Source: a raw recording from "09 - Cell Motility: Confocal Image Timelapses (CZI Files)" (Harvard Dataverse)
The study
The authors imaged live cells carrying a constitutive red reporter in hydrogels (3D culture inferred) to track motility. The conditions are Control, Stiff and CondMed (inferred: untreated, gel stiffening, conditioned medium), each with three gels and three fields per gel, in four sessions. Species, cell type and gel composition are not stated.

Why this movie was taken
It is one field of that collection: Stiff, gel 3, field 3. Left: red reporter in grey, maximum projection of 27 confocal planes (nominal step 5.67 µm). Right: the same signal in red over one middle brightfield plane, used to track gel drift. Each panel shows the same 639 µm field (1.07 µm/pixel). There are 9 frames, 1 h apart, labelled hours 37-45 (file clocks suggest about 2 h later); hour 0 and treatment timing are unknown. Contrast is fixed within the movie and the brightest parts saturate. Drift in xy and focus is uncorrected: motion shared by the whole field is gel or stage drift, and cells may brighten or fade by entering or leaving the imaged depth. Brightfield also shows objects outside that depth; large round outlines are unidentified.

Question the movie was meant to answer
Do the red cells move or change shape over 8 h in this gel, once motion shared by the whole field is set aside?

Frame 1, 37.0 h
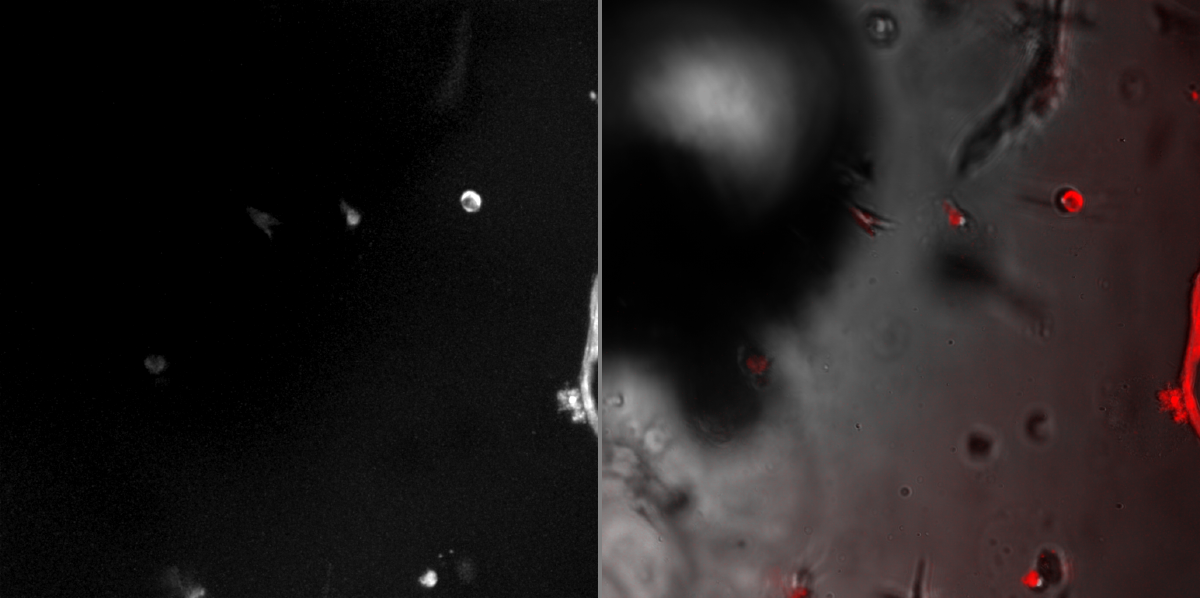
The system is a sparse population of living cells, probably embedded in a hydrogel, that make a red reporter continuously. The reporter shows where each cell body is and what outline it has, but it does not report motility or signalling. In other 3D gels, a cell moves by pushing out actin-based protrusions, gripping the matrix where it offers adhesion sites, contracting with myosin, and either degrading the network or squeezing through it. Stiffening can give firmer grip, but a denser network can also trap cells: in one synthetic gel, stiffer networks were slower to degrade and delayed spreading, although cells eventually spread more in them (PMC9036035). Whether these cells move at all over 8 h is what the series can test.

At 37 h the cells are in mixed states. One isolated cell is round, about 25 µm across, with a thick reporter arc on one side, a thinner rim elsewhere and an off-centre dim patch; it shows no clear protrusions. Two cells nearer the middle are polarised: one is tapered, with small granules next to its blunt end, a few of them faintly reporter-positive and so probably cell-derived; the other is forked, with thin processes that suggest it has engaged its surroundings. A dimmer, roundish cell lies beside the large shadow, which may be weakening its signal. At the right edge, a bright structure over 150 µm long, with a ragged clump beside it, is probably many cells along a gel boundary or crack. Shape alone does not establish migration.

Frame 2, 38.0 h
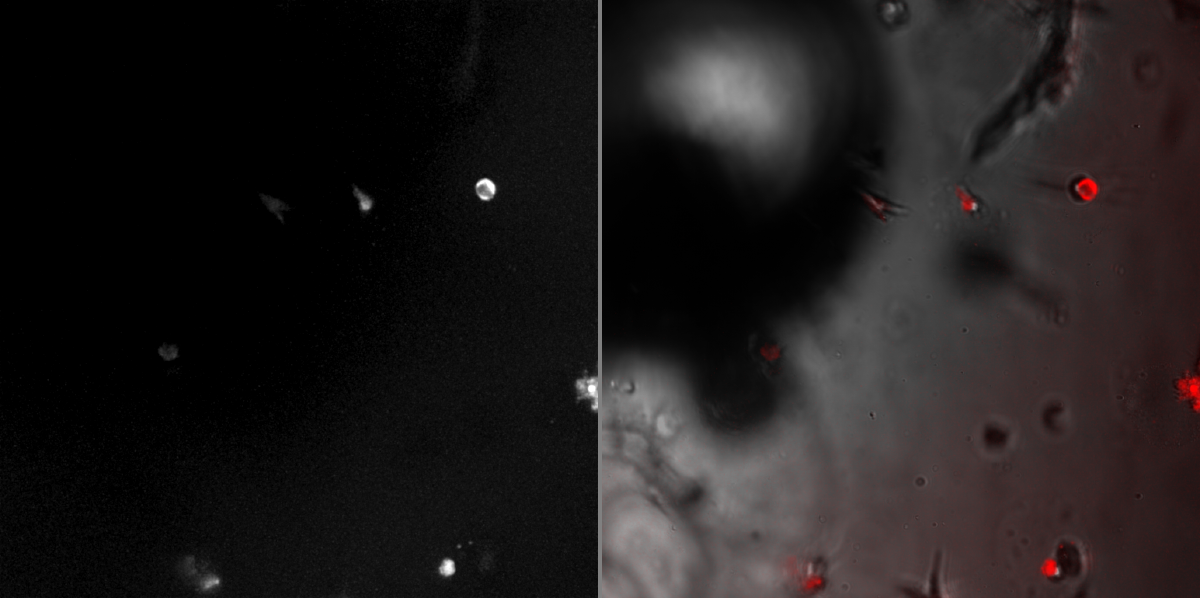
The cells show no clear migration of their own this hour: they are being carried with the gel. The round, tapered, forked and dim cells all move about 20 µm in the same direction, and small unlabelled specks and dark bodies between them move by nearly the same amount. Objects toward the bottom move slightly more sideways, as does the bright cell there, which keeps its place against its dark neighbour. That probably reflects slight rotation or deformation of the gel.

The round cell keeps its bright arc and round outline, about 25 µm across, and extends no visible protrusion. The forked cell keeps both prongs, and the tapered cell keeps its polarity and its length, about 30 µm. The forked and dim cells lose roughly a quarter to a third of their signal while the round and tapered cells hold theirs. Both faded cells lie at or under the large shadow, so local shading or depth is as likely as a change in the cells. Confinement by a tight mesh or slow, stable adhesion could each hold cells in place, and an hour cannot separate them. The long bright structure has been carried out of the field, so its disappearance is not cell loss.

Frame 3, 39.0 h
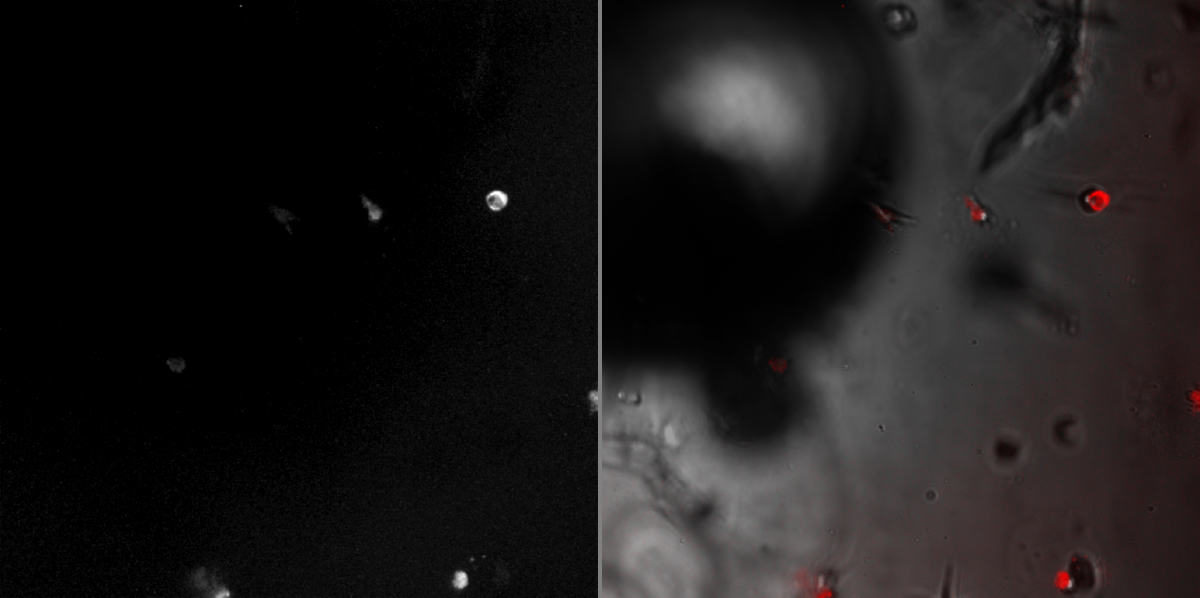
The cells still show no clear travel of their own. The gel reverses part of its previous path, carrying them another 15 µm or so sideways and back down the field, and the round, tapered, forked and dim cells keep step with the unlabelled specks and dark bodies near them. Cells and debris turning together is strong evidence that the motion belongs to the gel or stage. The lowest bright cell shifts a little further, but so does its dark neighbour, which again suggests uneven gel movement rather than crawling.

The tapered cell's thin process now stands out more sharply from its body, but it reaches no further: the cell is still about 30 µm long, and brightfield already showed the process at 37 h. It is therefore a standing process, not new outgrowth. One prong of the forked cell looks thinner, as its whole signal drops. All four cells and the gel background dim this hour, as do most cells in other fields of the same session, so fainter detection explains much of the apparent thinning. The round cell stays round, with its dim patch clearer. The ragged clump is being carried out of view and the lower-left cells reach the edge; neither is lost.

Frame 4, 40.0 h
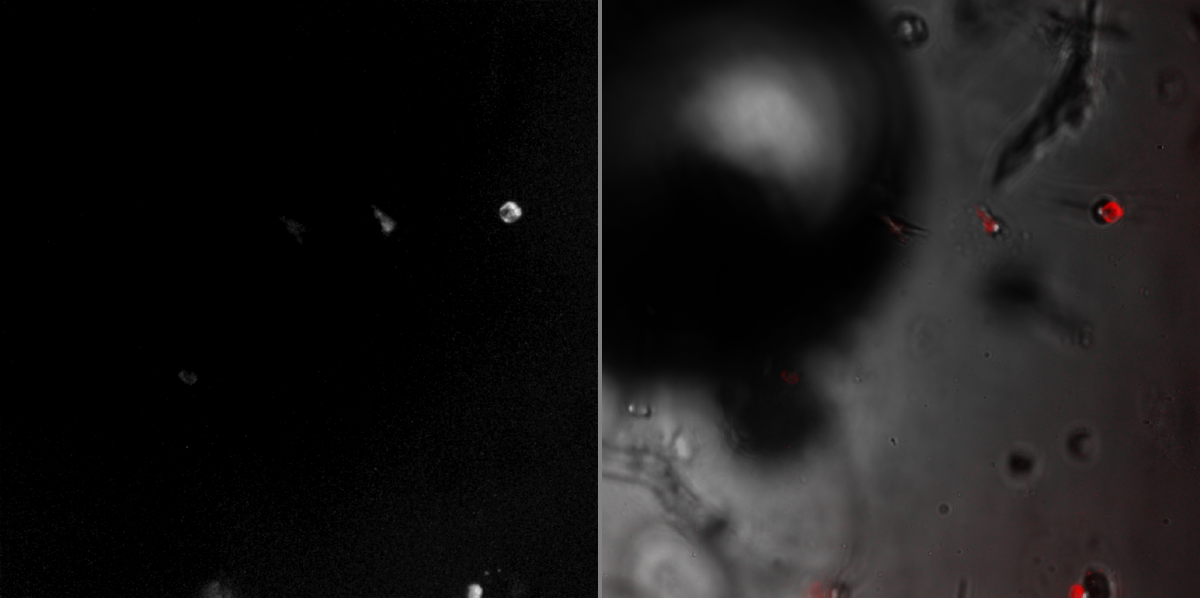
The cells again stay where they sit in the gel. The round, tapered, forked and dim cells are carried roughly 15-20 µm, and the specks and dark bodies around them move almost identically. The dim cell keeps its spacing to a nearby speck, so whatever forces these cells generate, none produces clear net migration over these three hours.

The round cell keeps the same diameter and overall roundness, with only small notches, but its reporter is less even: the dim patch has widened toward one side while the opposite arc stays bright. That is a gradual loss from one part of the cell, without a protrusion. Faint lines flank it in brightfield, but these could be thin processes, creases or strain in the gel.

The tapered cell keeps its process and its length. The forked cell keeps its longer prong, while the short one is barely detected, and the dim cell looks hollower. Most cells dim together, here and in other fields of the session, so weaker detection explains part of this. The forked and dim cells have fallen to less than a third of their 37 h signal, against about 60% for the other two, so something local, such as depth, the large shadow or reporter loss, adds to it.

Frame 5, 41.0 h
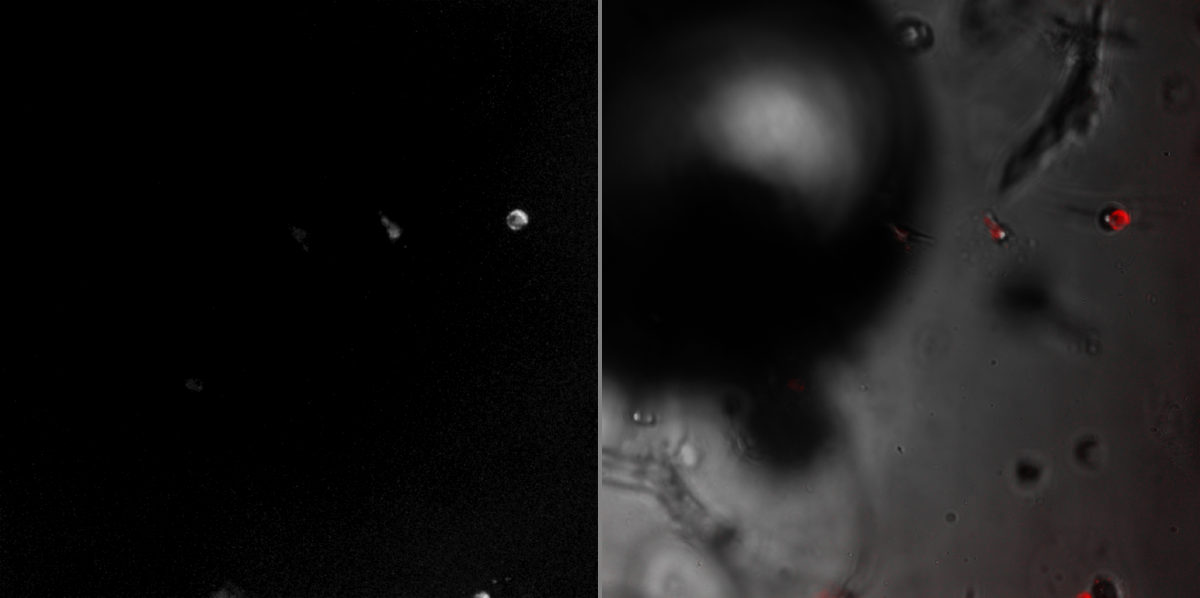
The cells still hold their places in the gel, and the gel itself is moving less: the round, tapered, forked and dim cells are each carried roughly 10-11 µm, about as far as the nearby specks and dark bodies. With four hours of matching displacement, any migration by these cells must be small or very slow.

The round cell extends no protrusion, and its reporter is less even than an hour ago: the dim patch now opens toward one side, leaving the rim clearly brighter opposite. The loss has run in the same direction since 38 h, so it looks like a progressive change rather than a fluctuating surface, though rotation or a small depth shift could also contribute. The faint lines beside it persist and travel with it without visible reporter, so gel creases or strain remain as plausible as thin processes.

The tapered cell keeps its polarity, with a narrow neck between body and tip. The forked and dim cells fade further, so the forked cell's less distinct prongs cannot be read as retraction, especially since the fine structure beside it persists in brightfield.

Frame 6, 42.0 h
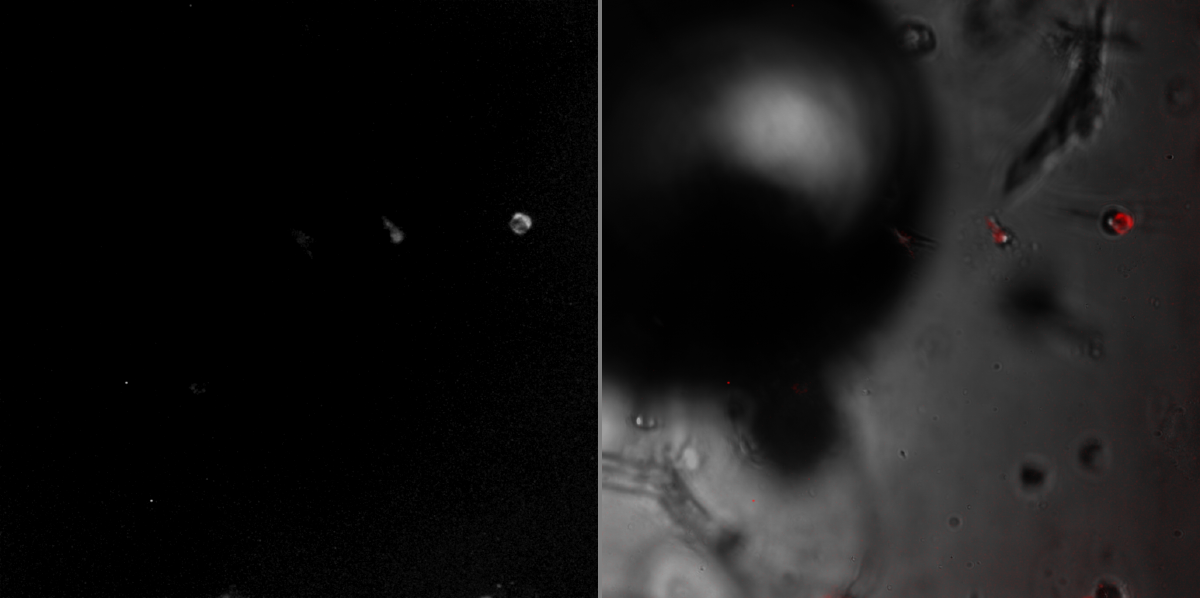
The cells still do not migrate measurably, and this is now a cleaner test because the gel has nearly settled. The round, tapered, forked and dim cells are each carried only about 5-6 µm, and nearby specks and dark bodies shift by a similar amount. With less shared motion to subtract, crawling of even half a cell diameter should have shown.

The tapered cell keeps its axis, with a compact, rounded body behind a slim tip. A cell that holds its polarity for hours without advancing is probably anchored or confined, though a quiescent cell would look similar. The round cell's reporter remains one-sided and patchy, with no protrusion.

All four cells are at or near their faintest so far and the gel background is almost gone. Cells in other fields of the same session, Control gels included, also dim over these hours, so much of the fading is shared by the imaging and is not a response of these cells. The forked and dim cells have fallen much further than that shared loss, to about a tenth of their 37 h signal. Depth, the advancing shadow or reporter loss could add to it; persistence of the fine brightfield structure beside the forked cell does not decide between them. The bright cell at the bottom is carried to the very edge of view.

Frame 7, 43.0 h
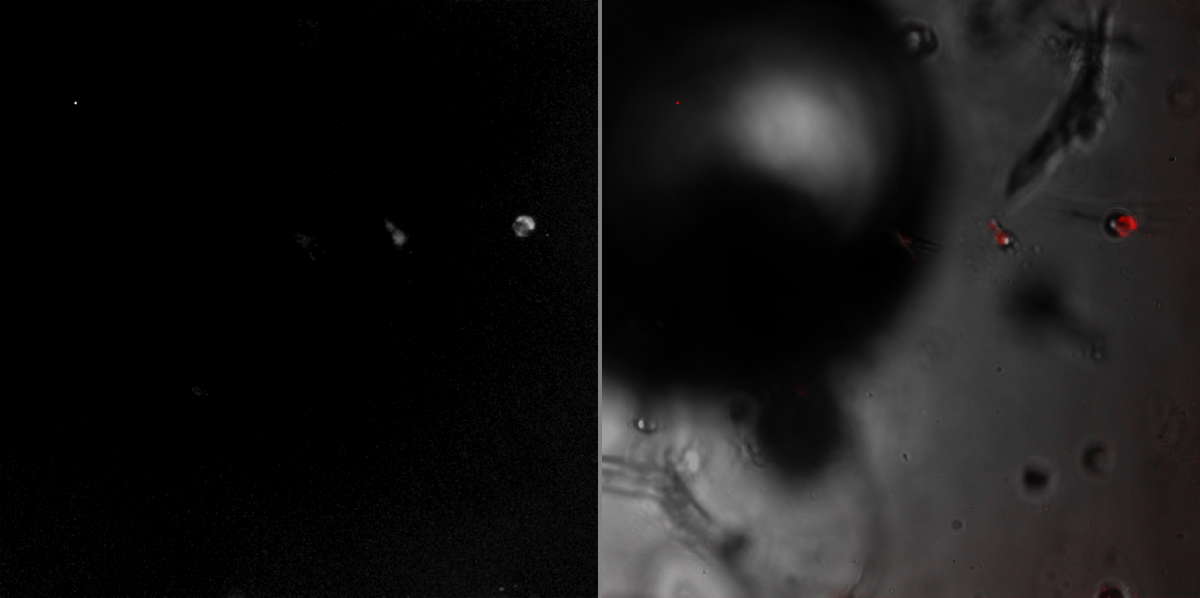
The cells stay in place, and the gel drift is now small. The round, tapered, forked and dim cells are each carried only about 3-5 µm, no farther than the specks and small dark bodies around them. Two successive quiet hours therefore give no sign of crawling, even from cells with processes. The large shadow is the exception: its edge still advances about 7 µm, further covering the forked cell. It is not moving with the cells' part of the gel, and may be a body at another depth.

The round cell's reporter is now plainly one-sided, with one bright arc and a dim, patchy remainder, while its brightfield outline stays roughly round. The bright side has gained little, so this looks less like material moving across the cell than like continued loss or reduced detection on one side. Rotation, a slight change in depth or early decline could each do this. The tapered cell keeps its axis, with a neck between body and tip, and the tip does not advance.

The forked and dim cells remain faint. The fine brightfield lines beside the forked cell persist in the same arrangement but carry no clear reporter along their length, so they may be creases or strain in the gel and cannot show whether its own prongs remain. Holding still fits confinement, stable anchorage or quiescence, and this field alone cannot attribute it to stiffening.

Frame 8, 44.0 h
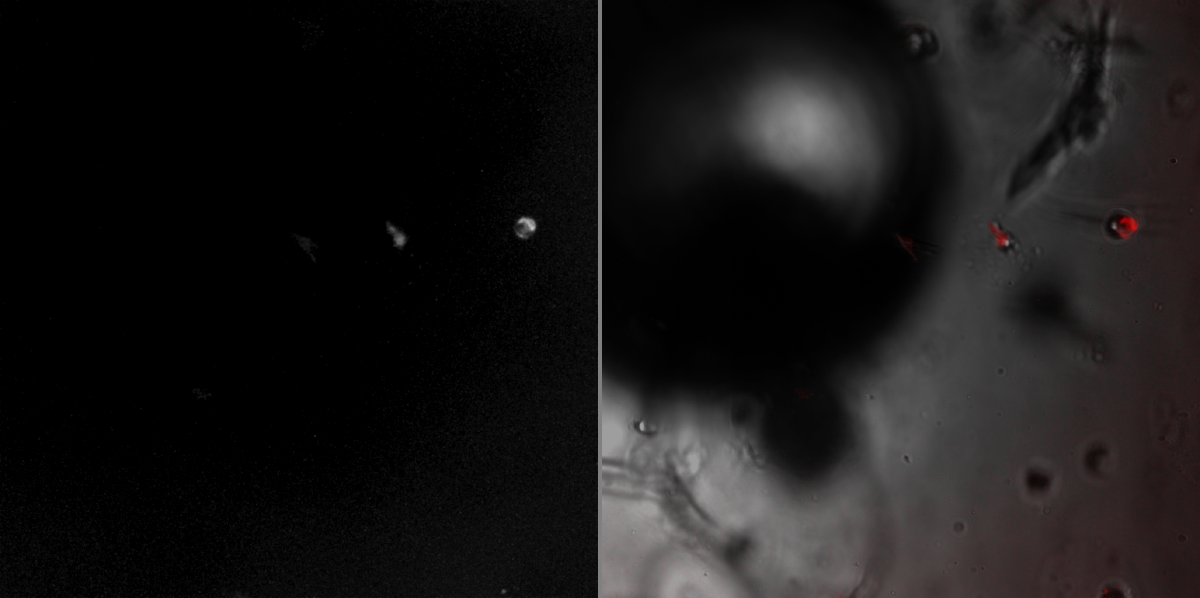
The cells remain in place: the round, tapered, forked and dim cells are each carried only about 2-4 µm, in step with nearby specks and small dark bodies, so three quiet hours now pass without measurable crawling. The large shadow again slides further, by about 7 µm.

The forked cell's reporter fills in again as a slim, pointed body along the same axis, with both ends almost where they were. The tapered cell, its reporter-positive granules and the gel background brighten in the same hour, and so do cells in other fields, so this is mainly recovered detection, not new reporter or regrowth. Bleaching would not reverse like this. The fine brightfield lines beside the forked cell run at an angle to its body and carry no clear reporter; they may be creases or strain in the gel.

The round and dim cells do not share the recovery. The round cell stays at about 40% of its 37 h signal and keeps its one bright side, again without a protrusion, which points to a change in that cell or its depth beyond the shared dimming. The tapered cell keeps its tip and axis. These shapes fit sustained anchorage or confinement, although quiescence remains possible.

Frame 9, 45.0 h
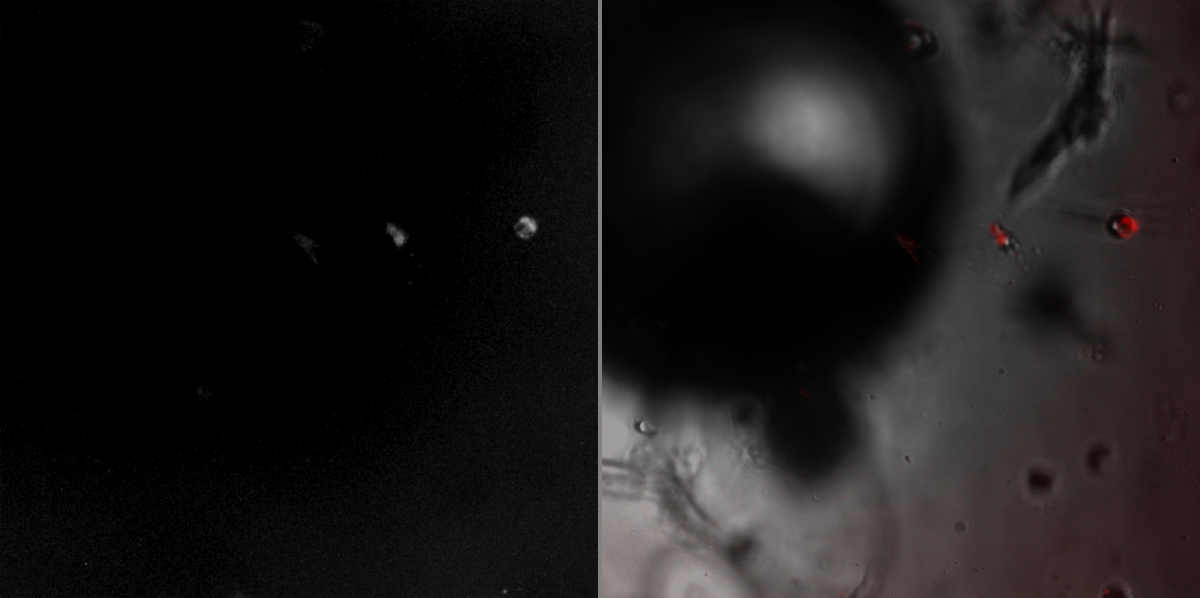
The cells end the series where they sit in the gel: the round, tapered, forked and dim cells are carried only about 1-2 µm, like the nearby specks and small dark bodies. Over eight hours, the tracked cells show no measurable crawling, only modest changes in outline.

The tapered cell looks more compact, with a blunter, thicker tip reaching about 2 µm less far. Brightfield shows the same thickening, so this is probably a real, small withdrawal or swelling of the process, although one interval cannot exclude a tilt or depth change. Its reporter-positive granules keep their arrangement beside it. The forked cell looks fuller between nearly unchanged ends as detection keeps recovering. The round cell does not recover: its reporter remains patchy and one-sided without a protrusion. The dim cell also stays barely visible, so shared dimming cannot explain it; greater depth, shading by the large shadow and reporter loss remain.

A faint reporter ring is clearer at the upper edge of the large shadow. It overlies a round body already visible in brightfield, so it is a resident cell becoming detectable, not an arrival. Confinement, stable adhesion and quiescence all remain possible. Cells in two Control fields also stay within a few µm of their places over these hours, so stillness here cannot be credited to stiffening.

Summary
Sparse reporter-expressing cells, probably embedded in the gel, stay at nearly fixed sites while the gel carries them. Crawling in 3D generally needs protrusion, adhesion or bracing, contraction, and space between or within the gel mesh. The reporter shows only outline and position, so it cannot say which of these is limiting. From 37 to 41 h the round, tapered, forked and dim cells are carried about 10-20 µm per hour, turning once after 38 h, and unlabelled bodies move and turn with them. From 42 h this slows to a few µm, which could be gel relaxation or stage settling. Signal falls to a minimum near 42-43 h and recovers by 45 h in the background and the tapered and forked cells; Control and other Stiff fields of the session also dip near 42 h, so much of this is shared imaging. The round cell loses reporter from one side and does not recover. The dim cell almost disappears, from depth, shading or reporter loss. The tapered cell keeps its axis and about 30 µm length, and its tip looks blunter at 45 h. Structures lost at the edges were carried out of view.

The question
Partly answered. The trackable cells show no clear migration in the image plane, but some change outline modestly. Between 37 and 45 h the cells shift about 50-65 µm and most nearby unlabelled bodies about 50-75 µm, all in the same general direction. The large shadow travels about 90-100 µm, so it is not a valid reference. The gel moves unevenly, so net crawling of several µm, up to roughly 10 µm, could be hidden, and references near the dim cell are sparse. Frames 42-45 h are the cleanest test of movement; 37, 41 and 45 h best show the round cell's change, and 44-45 h the tapered tip's. Vertical movement is not tested. Cells in two Control fields also stay within a few µm, although one there grows a side branch from a stationary body, so stillness of the body is not specific to Stiff. A few cells in one field per gel cannot test the effect of stiffening.

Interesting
1. The round cell's reporter, already thicker on one side at 37 h, becomes steadily more one-sided to 43 h and stays so without a protrusion. Its total signal ends near a third of the start while the tapered cell regains about 70%. This could mean rotation, depth change, blebbing, leakage or early decline. The change is fairly certain, its cause is not. Minute-scale 3D imaging with actin and viability markers, with and without myosin inhibition, would help.

2. The tapered cell holds its axis for eight hours without advancing, with small granules beside it throughout. A few granules carry reporter and keep their arrangement, roughly 20-50 µm from its body on the side away from the tip. They are probably cell-derived: fragments, vesicles or material left by earlier movement, already present at 37 h. The cell may be anchored, trapped or quiescent. I am confident about the persistence, but not the reason. Adhesion staining, membrane and death markers, and local softening or a degradable gel would separate these.

3. Fine lines flank the round cell and lie beside the forked cell, travelling with them without clear reporter. They could be creases or strain from cell pulling, gel defects, or thin processes. Another Stiff gel shows parallel striations across the field, away from cells, which favours gel texture. Confidence in a cell origin is low. Membrane dye would reveal processes; embedded beads, tracked before and after actin disruption, would reveal traction.

